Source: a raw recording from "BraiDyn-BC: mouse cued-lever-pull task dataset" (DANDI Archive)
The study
25 water-restricted, head-fixed mice were imaged over 15 sessions while trained to pull a lever with the right forelimb within 1 s of a tone and hold it for water. The collection links cortex-wide activity to movement and to behavioural change during learning.

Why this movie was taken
It is one routine recording of many, not chosen for what it shows: training day 6, male VGluT1-Cre::Ai162 mouse VG1-GC#51, 116 days old, awake. GCaMP6s in excitatory neurons reports population calcium, not single cells, imaged through intact skull. Olfactory bulbs at top, visual cortex at bottom, left hemisphere on the left. Left panel: blue-excited fluorescence, fixed contrast, gamma 0.8. Right panel: blue minus violet dF/F, brighter = more active, relative to each pixel's 25th percentile in this clip, -4.4% (black) to +22.7% (white); some blood-flow signal remains on vessels. The clip covers 0 to 59.4 s in 199 frames, each averaging 9 raw frames (about 0.3 s), so faster changes are blurred. Spatial scale not recorded. Tones (0.2 s): 3.8, 11.0, 21.4 s (pull too short, no water); 27.1, 34.2, 49.6, 56.9 s (successful). Water: 27.8, 34.8, 50.2, 57.3 s. Pulls also occurred outside tone trials, e.g. 16.7-16.9 and 42.2-43.5 s; licks and body movement were logged.

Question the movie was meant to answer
Does activity across the dorsal cortex change around tones, pulls, licks, water and other movement, and if so where and when?

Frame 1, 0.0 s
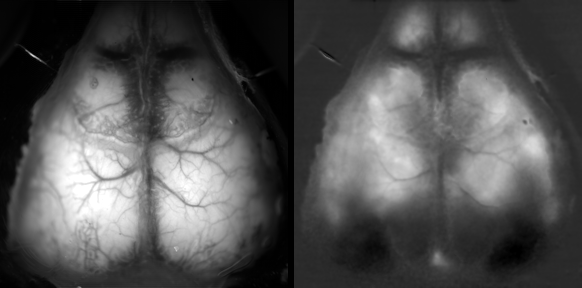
The dorsal cortex of this awake mouse is a bilateral sheet of areas that jointly process sensation and movement. Behind the olfactory bulbs lie the frontal and motor areas, then somatosensory cortex with its limb, trunk and whisker maps, retrosplenial cortex along the midline and visual cortex at the back. Excitatory neurons carry GCaMP6s, so each patch reports the pooled calcium of many cells and their processes, rising with spiking and decaying over roughly a second. The raw fluorescence mostly shows expression and the vessels that shadow it; the corrected signal shows activity. The task requires the mouse to turn a tone into a right-forelimb pull, which should recruit left motor and forelimb cortex, while licking and body movement usually engage both hemispheres.

The cortex is already active nearly 4 s before the first tone: frontal and somatosensory areas on both sides, and the olfactory bulbs, sit well above their clip baseline, while visual and posterior retrosplenial cortex are near or below theirs. This symmetric front-to-back split probably reflects movement, whisking or arousal rather than the cue, though one frame cannot tell. The small posterior midline spot lies near the venous sinuses and may be residual blood signal.

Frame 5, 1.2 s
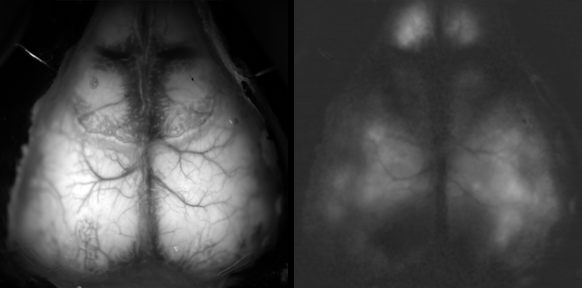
The frontal and motor areas of both hemispheres are going quiet, their calcium falling steadily to near baseline by 1.2 s. That pace fits GCaMP6s decay after a burst of firing has largely ended. Somatosensory cortex dims more slowly and still stands out, so either its input lasts longer or its neurons were driven later. The fall comes before any tone, so it is probably the end of a spontaneous bout of movement or arousal.

Meanwhile, visual cortex loses its deep trough, and from 0.9 s right posterolateral cortex, around the border of whisker, parietal and visual areas, becomes active while its left counterpart brightens only faintly. This late, lopsided rise could reflect one-sided whisker or visual input, or a spontaneous wave; the frames cannot separate these. The olfactory bulbs stay high as the frontal cortex falls, so their activity is at least partly independent, perhaps sniff-driven. The posterior midline spot has vanished, leaving its origin uncertain.

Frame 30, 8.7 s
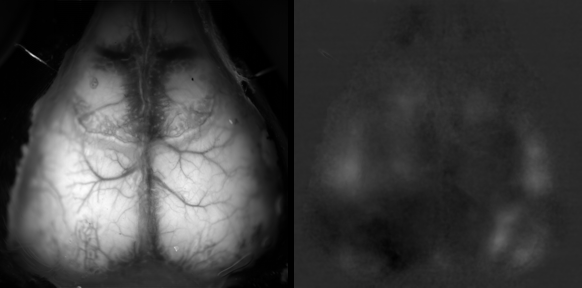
The cortex answers the tone trial with a broad, bilateral burst that ends in sequence. Before the 3.8 s tone, most areas had settled, yet lateral somatosensory cortex (probably whisker or face territory) was already active on both sides at 3.6 s, the right earlier. Frontal-motor cortex climbs most steeply at 4.2 s, after the tone but also as licking (logged from 4.0 s) and the too-short pull (4.3 to 5.1 s) begin. One second after the tone, frontal-motor and somatosensory areas are strongly active together; sound, action and arousal cannot be separated here.

By 6.3 s frontal cortex has quieted, while medial limb-trunk somatosensory cortex stays high, most sharply in a left focus. A second brief pull is logged at 6.0 s, so renewed limb or body movement and its feedback probably sustain this patch. The olfactory bulbs peak again now, out of step with frontal cortex. At 7.5 s frontal and right lateral areas fall below baseline, through reduced firing or uncorrected delayed blood flow, then recover by 8.7 s, leaving weak lateral and right visual patches.

The posterior midline spot returned at 4.2 s, as licking and pulling began, alongside signal on the anterior midline vessels, which favours a vascular or movement origin.

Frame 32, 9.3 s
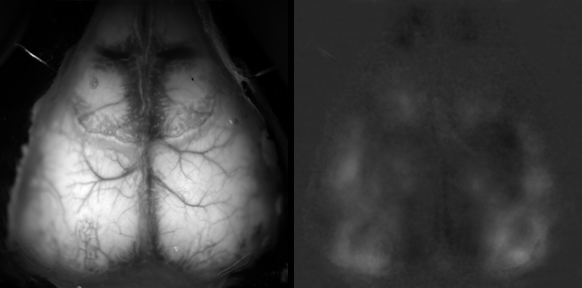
Visual cortex becomes active in both hemispheres, about 1.7 s before the next tone and with no cue or water to explain it. The right side leads: its activity, already present at 8.7 s, strengthens toward the posterior edge by 9.0 s, while left visual cortex is still in a trough. By 9.3 s the left has climbed above baseline within about one frame, in a rough mirror image of the right. A rise this fast fits a new volley of firing better than slow blood-flow recovery.

Both patches curve around a dimmer centre, most clearly on the right. This may reflect activity at the margins of primary visual cortex or in surrounding higher visual areas, but borders are not mapped here. A spontaneous event shared through callosal or thalamic pathways is plausible, as is an eye movement or change in arousal.

Lateral somatosensory cortex stays active on the left and weakens on the right, where more medial somatosensory cortex sinks below its surroundings. The olfactory bulbs are now low, so visual activation does not require their engagement.

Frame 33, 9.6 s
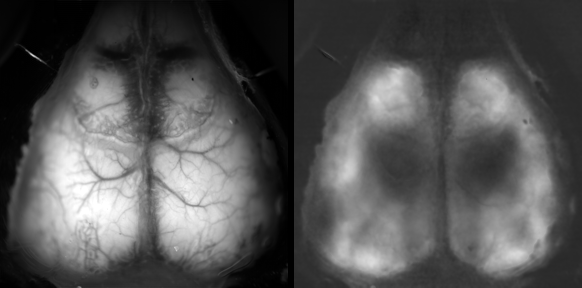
Excitatory networks across both hemispheres fire almost together, turning the visual event into a cortex-wide one within about one frame (0.3 s). Frontal-motor cortex, only faintly active at 9.3 s, joins a strong arc through lateral somatosensory cortex to posterior visual cortex, with retrosplenial cortex rising about half as much. So steep a rise means a large synchronous volley; blood flow is too slow to produce it, and any brain movement here is too small to produce such broad, mirrored patches.

Medial somatosensory cortex, probably limb and trunk territory, stays low on both sides, as do the olfactory bulbs. After the first tone, medial somatosensory cortex was active, so this is not simply a repeat of that response. No tone, water, pull or lick falls here, and logged body movement averages below the session mean from 8 to 10 s. A spontaneous synchronous discharge is therefore plausible, though a small whisker or face movement with arousal remains possible. Brief, bilateral epileptiform events are described in some GCaMP6 lines, chiefly Emx1-Cre with Ai93 [PMC5604087]; that work does not cover this reporter. The earlier visual activity may have been the volley's leading edge.

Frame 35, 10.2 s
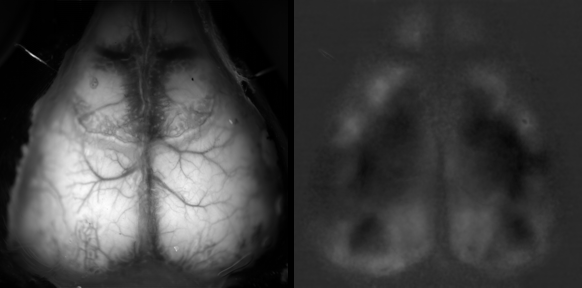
The cortex-wide volley ends almost as abruptly as it began. Excitatory populations stop driving new calcium influx, and the signal drops through 9.9 s to near or below baseline in frontal and somatosensory areas by 10.2 s. That is fast for GCaMP6s, so firing probably all but stopped; delayed blood-flow signal may deepen the drop. Such brevity fits either a short movement-linked burst or a synchronous discharge.

The decline is uneven. Medial frontal-motor cortex loses its activity first, leaving an anterolateral frontal-to-somatosensory strip, stronger on the left. Medial somatosensory cortex sinks below baseline, and the trough spreads laterally, especially on the right. Retrosplenial and medial visual cortex lag: they are as active at 9.9 s as at the volley's onset and keep about 4% at 10.2 s, so their firing outlasted the rest. Farther laterally, a visual focus on each side falls below baseline within a still active surround, supporting the ring-like pattern noted earlier: inhibition after the volley is possible, as is uneven residual blood signal.

The olfactory bulbs brighten faintly at 10.2 s as cortex quiets, again out of step with it. The next tone is still 0.8 s away.

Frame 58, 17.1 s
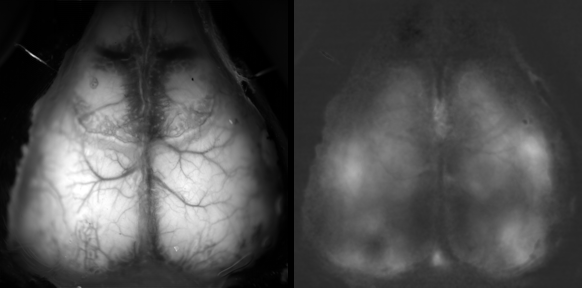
The cortex rebounds from a trough into another tone-trial sequence, then becomes active again around an uncued pull. Frontal and lateral cortex sink about 4% below baseline by 10.8 s, then rise weakly together from 11.4 s, after the 11.0 s tone and as the too-short pull (11.3 to 12.1 s) begins. By 12.6 s activity is concentrated in medial limb-trunk cortex and the olfactory bulbs, while visual cortex is deeply low. The same late pairing followed the first failed trial. The medial response is again bilateral, only slightly stronger on the left, and logged body movement is above average from 12 to 14 s, which favours posture or whole-body feedback over input from the right forelimb alone. It fades through 13.8 s, and frontal, lateral and visual cortex are well below baseline by 14.4 s. Frontal and lateral areas then lift within about 0.6 s, abrupt for blood volume alone.

By 15.9 s, before the 16.7 s pull, lateral somatosensory, visual and frontal areas have risen while medial somatosensory cortex stays low. Medial cortex joins from 16.8 s, while the brief pull is under way or just ending, consistent with limb or body feedback. The preceding rise may reflect preparation, whisking or arousal. Midline vascular signals reappear at 11.4 and 16.8 s, with the pulls, suggesting they accompany movement.

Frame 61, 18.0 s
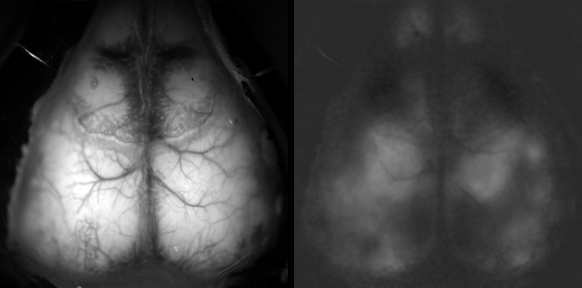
Medial limb-trunk somatosensory cortex stays active after the uncued pull while lateral and frontal cortex quiet around it. The right medial patch strengthens modestly by 17.4 s, about 0.5 s after the pull ended, first with a brighter rim and then more evenly, and the left gains by 18.0 s. Because both hold or rise while neighbouring areas lose more than half their signal, they are not just lingering calcium; renewed firing from limb feedback, lever release or postural adjustment is plausible, and logged body movement is above average from 16 to 18 s. Sharp posterior edges suggest the activity respects area borders, and involvement of both hemispheres again argues against feedback from the right forelimb alone.

Lateral somatosensory and visual activity wanes, leaving a small right lateral focus and a diffuse left remnant. Anterolateral frontal cortex falls below baseline by 18.0 s, while the olfactory bulbs rise from 17.7 s.

This late pairing of medial cortex and bulbs, seen after both failed trials, now follows a pull without a tone. The "tone-trial sequence" is therefore better read as movement- or state-related, with bulb activity perhaps reflecting sniffing.

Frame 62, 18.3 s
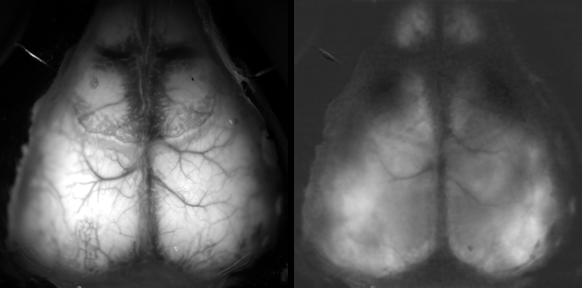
A new volley of excitatory firing spreads through the posterior cortex of both hemispheres within about one frame, 1.4 s after the uncued pull ended and 3.1 s before the next tone. Posterolateral and visual cortex rise most, where activity had been waning, and previously quiet retrosplenial and medial visual cortex join more weakly, as does a medial frontal strip, stronger on the left. Vessels and the midline sinus stay dark against the brighter tissue, and the speed favours firing over blood flow.

Medial limb-trunk cortex rises less, more on the left than the right, so its patches merge into their surroundings, and anterolateral frontal cortex stays below baseline. Retrosplenial cortex joined the 9.6 s volley too; the difference is that frontal and lateral somatosensory cortex led then and are largely spared now, while the olfactory bulbs, silent then, rise strongly. The bulbs are therefore not consistently out of step with cortex. No pull or lick is logged, and body movement is only average from 18 to 20 s, so a spontaneous synchronous event is plausible, as is whisking, sniffing or arousal.

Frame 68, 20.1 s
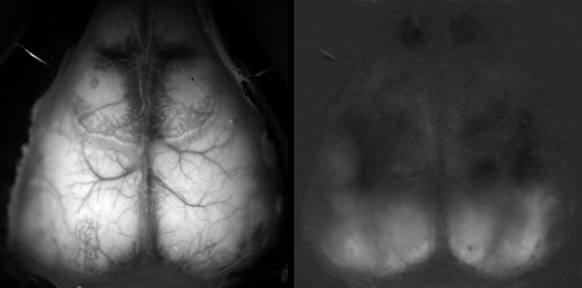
Visual and neighbouring posterolateral cortex keep firing after the volley, while the rest of the dorsal cortex drops out. Their calcium peaks at 18.6 to 18.9 s, most strongly in right posterolateral cortex, where it exceeds the display range, then fades over more than a second. The 9.6 s volley had collapsed within about 0.6 s, so posterior firing here probably tapered off, perhaps sustained by eye movement, whisking or arousal. By 20.1 s, medial and lateral visual bands remain, with a dimmer strip between them on the right.

The anterolateral frontal trough deepens until 19.5 s, then largely recovers as lateral somatosensory cortex becomes the lower region. Inhibition or imperfectly corrected blood flow trailing earlier activity could produce this shift. The right medial limb patch reverses from active to a focal trough, so its post-pull drive has ended, while a faint left remnant lasts longer. The olfactory bulbs peak at 18.6 s and fall below baseline by 20.1 s, outlasted by visual activity.

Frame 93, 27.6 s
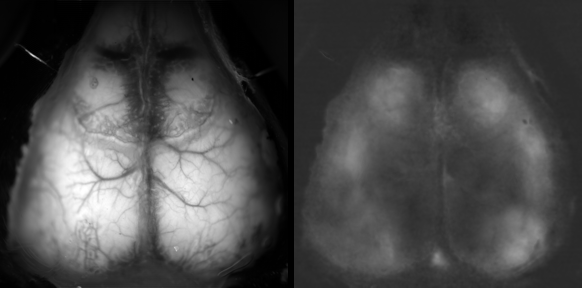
The cortex runs its movement-related sequence a third time, then engages frontally twice around the successful trial. At the 21.4 s tone, visual cortex is weakly active and the rest is quiet. Frontal and somatosensory areas rise from 21.9 s, just after pulling and licking start (both 21.7 s), and by 22.5 s the right medial limb-trunk patch stands out. At 24.0 s activity has moved to medial limb-trunk, posterolateral and visual cortex and the olfactory bulbs, while anterolateral frontal cortex is in a trough that deepens until 24.9 s. Most of the cortex is dim by 25.2 s.

Frontal-motor and lateral somatosensory cortex are active at 26.4 s, 0.7 s before the tone, but this episode mostly fades by 27.0 to 27.3 s while visual cortex fires strongly, peaking on the right at 27.0 s. It is not a steady build-up to the pull. A second, steeper frontal and lateral rise comes at 27.6 s, 0.5 s after the tone, as pulling (27.5 s) and licking (27.6 s) start and just before water, so cue or action could drive it. Both sides respond, with no clear left-motor bias. Medial limb-trunk cortex is only starting to rise, consistent with its later engagement in earlier trials.

The posterior midline spot appears from 21.6 to 23.4 s and at 27.6 s but not during the strong 24.0 s activity, further favouring a vascular or movement origin.

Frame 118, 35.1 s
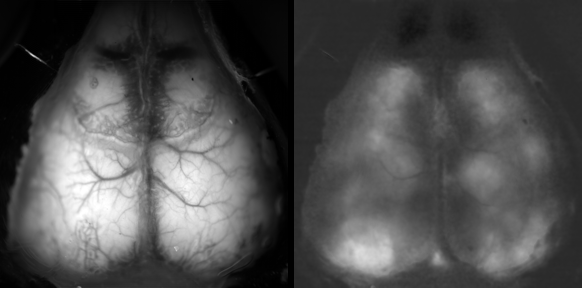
The first rewarded trial follows much the same sequence as the failed ones, but frontal-motor activity lasts longer. It peaks on both sides at 28.2 s, 0.4 s after water and in the middle of pulling and licking (both logged until 29.2 s). At 28.8 s frontal and medial limb-trunk cortex are active together while visual and retrosplenial cortex are low. Frontal cortex remains weakly active at 30.0 s, 2.9 s after the tone, whereas by similar delays in failed trials it had quieted or fallen into a trough. The failed pulls lasted about 0.8 s; this one was held for 1.7 s with another pull at 29.7 s, so longer action may prolong the drive as well as licking or reward. By 31.2 s activity has moved to a broad posterior field and the bulbs as frontal cortex returns to baseline, and an anterolateral frontal trough follows by 31.8 s, so this late phase does not require missing the reward.

Most cortex is quiet by 33.9 s, apart from lateral somatosensory spots and weaker frontal and visual activity. Frontal and medial limb activity then rises from 34.5 s, after the 34.2 s tone and as licking (34.4 s) and pulling (34.6 s) start, and frontal activity steps up again by 35.1 s, after water at 34.8 s. Cue or action fits the onset; reward may add to it. Left visual cortex is now strongest and the bulbs are below baseline, so visual activity again occurs without them.

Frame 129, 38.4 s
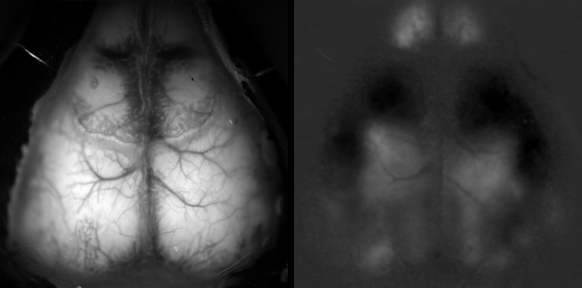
The second rewarded trial shifts from frontal-motor and left visual drive to sustained firing in medial limb-trunk cortex. Left limb cortex peaks around 36.6 s, brightest in an anterolateral strip that may be forelimb territory, and the right patch peaks slightly later, around 36.9 to 37.2 s. The first pull ended at 36.1 s, but more brief pulls are logged at 36.9 to 37.4 s, and body movement from 36 to 38 s is the greatest in the clip. Renewed movement can therefore account for the right patch's late rise, while feedback from the right forelimb could give the left its lead. Both patches outlast water by about 3 s and spread toward parietal cortex, so firing probably continues beyond calcium decay.

Lateral somatosensory cortex falls below baseline first, then frontal cortex joins the trough by 37.2 s, 3.0 s after the tone. Reward alone therefore does not hold frontal cortex active for that long. Inhibition or uncorrected blood flow could deepen the trough.

The olfactory bulbs rise as frontal cortex falls. Midline vascular signals vanish together by 37.8 s. Licking had ended at 36.2 s, so they follow pulling or body movement better than licking. At 38.4 s limb cortex is fading, while faint medial posterior bands and a left visual focus emerge.

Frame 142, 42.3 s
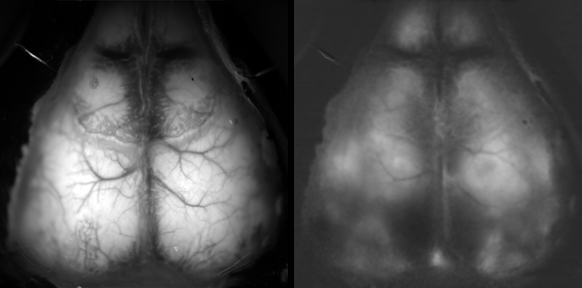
Excitatory networks fall quiet, then fire together across frontal and somatosensory cortex just before and into an uncued pull. Limb cortex loses most of its activity by 39.0 s and is below baseline on the left by 39.3 s, while the frontal trough lifts. Small foci then take over: left lateral somatosensory cortex (probably whisker territory) at 39.6 s, its right counterpart by 41.1 s, and visual patches on both sides. Whisking or spontaneous activity could drive these.

By 41.7 s, about 0.5 s before the logged pull (42.2 s), medial limb-trunk cortex has risen on both sides around dimmer centres, with lateral areas and the bulbs. Medial cortex can therefore engage before the lever moves. Licking is logged from 42.0 s, also before the pull, and midline vascular signals are already returning, so the animal was probably starting to move; preparation, posture or limb movement too small to register could recruit the limb areas. By 42.3 s frontal-motor cortex has joined strongly, without clear left dominance, while retrosplenial and medial visual cortex stay low. The posterior spot strengthens too, again tracking movement.

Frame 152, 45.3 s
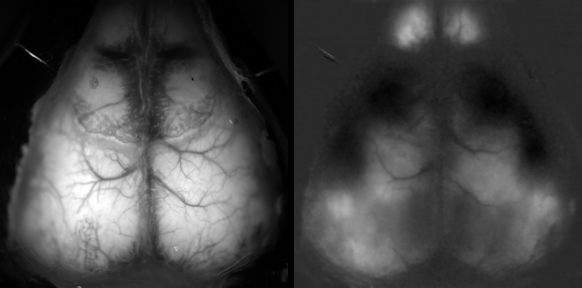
The cortex fires strongly in frontal-motor and limb areas early in the uncued pull, loses frontal activity before the pull ends, then hands activity backward. Medial limb-trunk cortex peaks at 42.6 s, most sharply in a left strip that may include forelimb territory, consistent with right-limb drive or feedback, although the right patch is equally strong. Frontal activity holds through 42.9 s and has halved by 43.5 s, the end of the pull; by 43.8 s frontal and lateral somatosensory cortex are nearly quiet, leaving the limb patches isolated with crisp edges. They then fade slowly as posterolateral and visual cortex rise, with bilateral posterolateral foci by 45.3 s. A brief further pull at 44.8 s and above-average body movement from 44 to 46 s may help sustain them. The olfactory bulbs, already active at pull onset, dip only at 42.9 s and climb again from 43.2 s, before the lever is released, so any change in sniffing does not wait for the pull to end.

The anterolateral trough deepens for over a second from 44.4 s and covers areas just active. Inhibition may contribute, but this delay makes uncorrected blood-volume change a candidate too. Midline vascular signals persist until about 44.7 s, more than a second after the main pull, so they follow continuing movement. With no tone or water, this full sequence confirms that neither is required.

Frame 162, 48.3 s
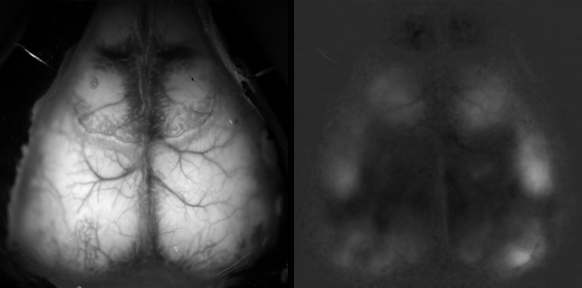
The cortex finishes the post-pull sequence in visual areas, then settles into small lateral foci before the next tone. Left visual cortex peaks at 45.6 s as the limb patches fade; by 46.8 s it has weakened, leaving a compact right visual focus that persists to 48.3 s. The olfactory bulbs stay bright until 46.2 s, then fall below baseline by 48.3 s, perhaps as sniffing subsides; logged body movement drops to half the session mean from 46 s.

The anterolateral trough lifts largely between 45.9 and 46.2 s. That is quick for blood-volume recovery, so a vascular explanation alone is probably incomplete: returning excitatory firing, or release from inhibition, likely contributes.

Lateral somatosensory cortex, probably whisker or face territory, becomes active on the left by 47.4 s. The right side follows and dominates by 48.3 s, echoing the left-then-right order at 39.6 to 41.1 s. Unequal whisking or a spontaneous event could produce this. Frontal-motor cortex is also mildly active 1.3 s before the tone, while medial limb and retrosplenial cortex stay low, so this resembles the earlier pre-movement state.

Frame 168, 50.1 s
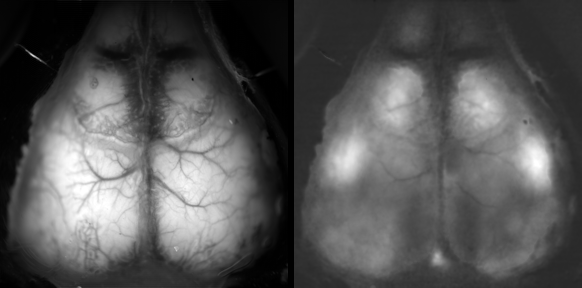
The tone triggers, or the resulting pull is accompanied by, a new bilateral volley in frontal-motor and lateral somatosensory cortex, the clearest post-tone onset so far. Frontal activity stays weak and roughly flat until 49.5 s, with no build-up, and the frame that spans the tone itself shows no rise. In the next frame, 0.2 to 0.5 s after tone onset, both frontal areas and lateral somatosensory patches (probably whisker or face) have jumped, and they strengthen by 50.1 s. Pulling and licking are both logged from 50.0 s, within that same first frame. Reward (50.2 s) cannot explain the onset, but sound, pull, licking and arousal remain entangled. The near-symmetry again shows no left forelimb bias.

Medial limb-trunk cortex climbs out of its trough to moderate activity, and the bulbs lift slightly. The posterior midline spot also returns before water, again suggesting movement or a vascular source.

Left visual cortex fired a separate burst, peaking around 49.2 s and fading before the tone; the right side responded weakly around a dim centre. Spontaneous activity or eye movement might explain it.

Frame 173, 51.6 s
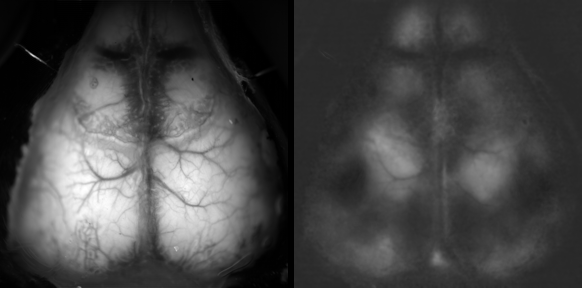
The cortex keeps firing in medial limb-trunk areas while frontal-motor and lateral somatosensory activity falls away during the first 1.4 s after water. Frontal activity holds through 50.4 s, then declines over about a second with no second volley, so the reward adds no obvious separate frontal burst, though the continued pull (to 52.0 s) and licking (to 51.4 s) may help sustain the weak activity left at 51.6 s. Lateral somatosensory cortex falls faster, with the left slightly ahead of the right.

Both limb patches peak at about 50.4 s, dip slightly at 51.0 s and recover by 51.6 s, so they stand out mainly because their surroundings quiet. The left again extends into an anterolateral strip, possibly forelimb territory, while the right stays rounder. Such persistence exceeds calcium decay, so firing probably continues, from limb feedback during the hold or from posture.

A trough opens at the posterior edge of the left lateral patch at 50.7 s, while that patch is still active, then deepens. Local inhibition could start it this early, although uncorrected blood volume remains possible. Posterior visual bands peak around 50.4 to 50.7 s and fade. The olfactory bulbs rise from 51.0 s, perhaps with sniffing, and midline vascular signals persist.

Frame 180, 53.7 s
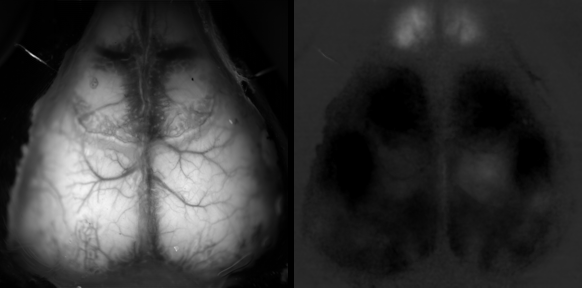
The excitatory networks end the rewarded trial by shutting down nearly the whole dorsal cortex. The left limb-trunk patch holds to about 51.9 s, while the lever is still held, and the right peaks at 52.5 s, about half a second after its release at 52.0 s, and is faintly active at 53.7 s. The second rewarded trial had a similar left-then-right order, which fits drive or feedback from the right forelimb followed by lever release or posture; body movement is logged as above average throughout.

Frontal-motor cortex slips below baseline by 52.8 s and keeps sinking for another second, as lateral somatosensory troughs deepen on both sides. Ongoing decline well after firing faded makes uncorrected blood volume a possible contributor, alongside reduced firing or inhibition. Visual cortex also falls below baseline, and only a brief right posterolateral focus appears, around 53.1 to 53.4 s. The backward handover seen after several earlier bouts has therefore not developed so far.

The olfactory bulbs strengthen, peaking around 53.1 s, and stay active, so this is not global dimming. Midline vascular signals and the posterior spot fade sharply between 52.2 and 52.8 s. Licking had stopped at 51.4 s, so they follow the lever release more closely.

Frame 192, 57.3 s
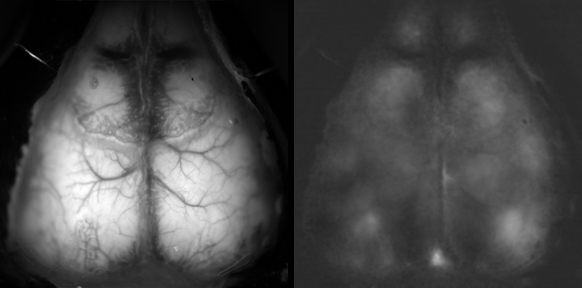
The excitatory networks come out of the post-trial shutdown and fire across frontal, lateral and posterior cortex around the last tone. The frontal and lateral troughs lift by about 4% within one frame, from 53.7 to 54.0 s, which is fast for blood volume; returning firing or release from inhibition probably contributes. Retrosplenial cortex brightens on both sides with small left parietal and posterolateral foci, then lateral somatosensory patches (probably whisker or face) take over by 54.6 to 54.9 s, the right lasting longer.

By 56.4 s, in a frame that ends before the 56.9 s tone, frontal cortex has already risen, more on the right, and right posterolateral cortex joins by 56.7 s around sharply inactive medial limb-trunk cortex. Whisking, preparation or arousal is a likelier start than the cue. A second, smaller frontal increase at 57.3 s follows the tone and the start of licking (57.0 s) and pulling (57.1 s). By then limb-trunk cortex has become moderately active on both sides, consistent with the successful pull. Water is only now arriving, so reward cannot explain this. The posterior spot and midline vascular signals rise from 57.0 s, with licking and pulling, and the bulbs rise too, again suggesting movement.

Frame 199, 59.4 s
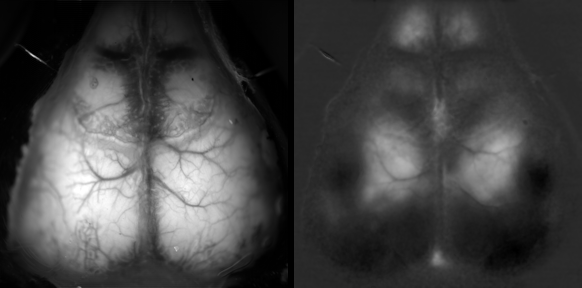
The cortex ends the recording by handing its firing from frontal-motor areas to medial limb-trunk cortex, as limb-trunk cortex came to dominate after each earlier reward. Frontal activity strengthens slightly at 57.6 s, 0.3 s after water, then fades to a weak remnant; the ongoing pull or licks (logged to 58.9 and 59.0 s) could explain this small rise as well as reward could. The right posterolateral focus dies away in under a second.

A focus in left limb-trunk cortex brightens from 57.9 s and is strongest around 58.8 s, then holds, while the right patch keeps gaining until 59.4 s. The clip ends too soon to say whether the right really peaks later. Such sustained growth needs continued firing, plausibly from limb feedback during the hold, its release or posture; another brief pull is logged at 59.2 s. The right patch also extends anterolaterally here, at least as strongly as the left, so this strip is not specific to right-forelimb drive.

Lateral troughs open first on the left, then the right, and visual cortex sinks too, through inhibition, reduced firing or residual blood signal. The bulbs rise from 58.2 s, while midline vascular signals persist past the last logged lick, fitting movement better than licking alone. The clip ends before any backward handover.

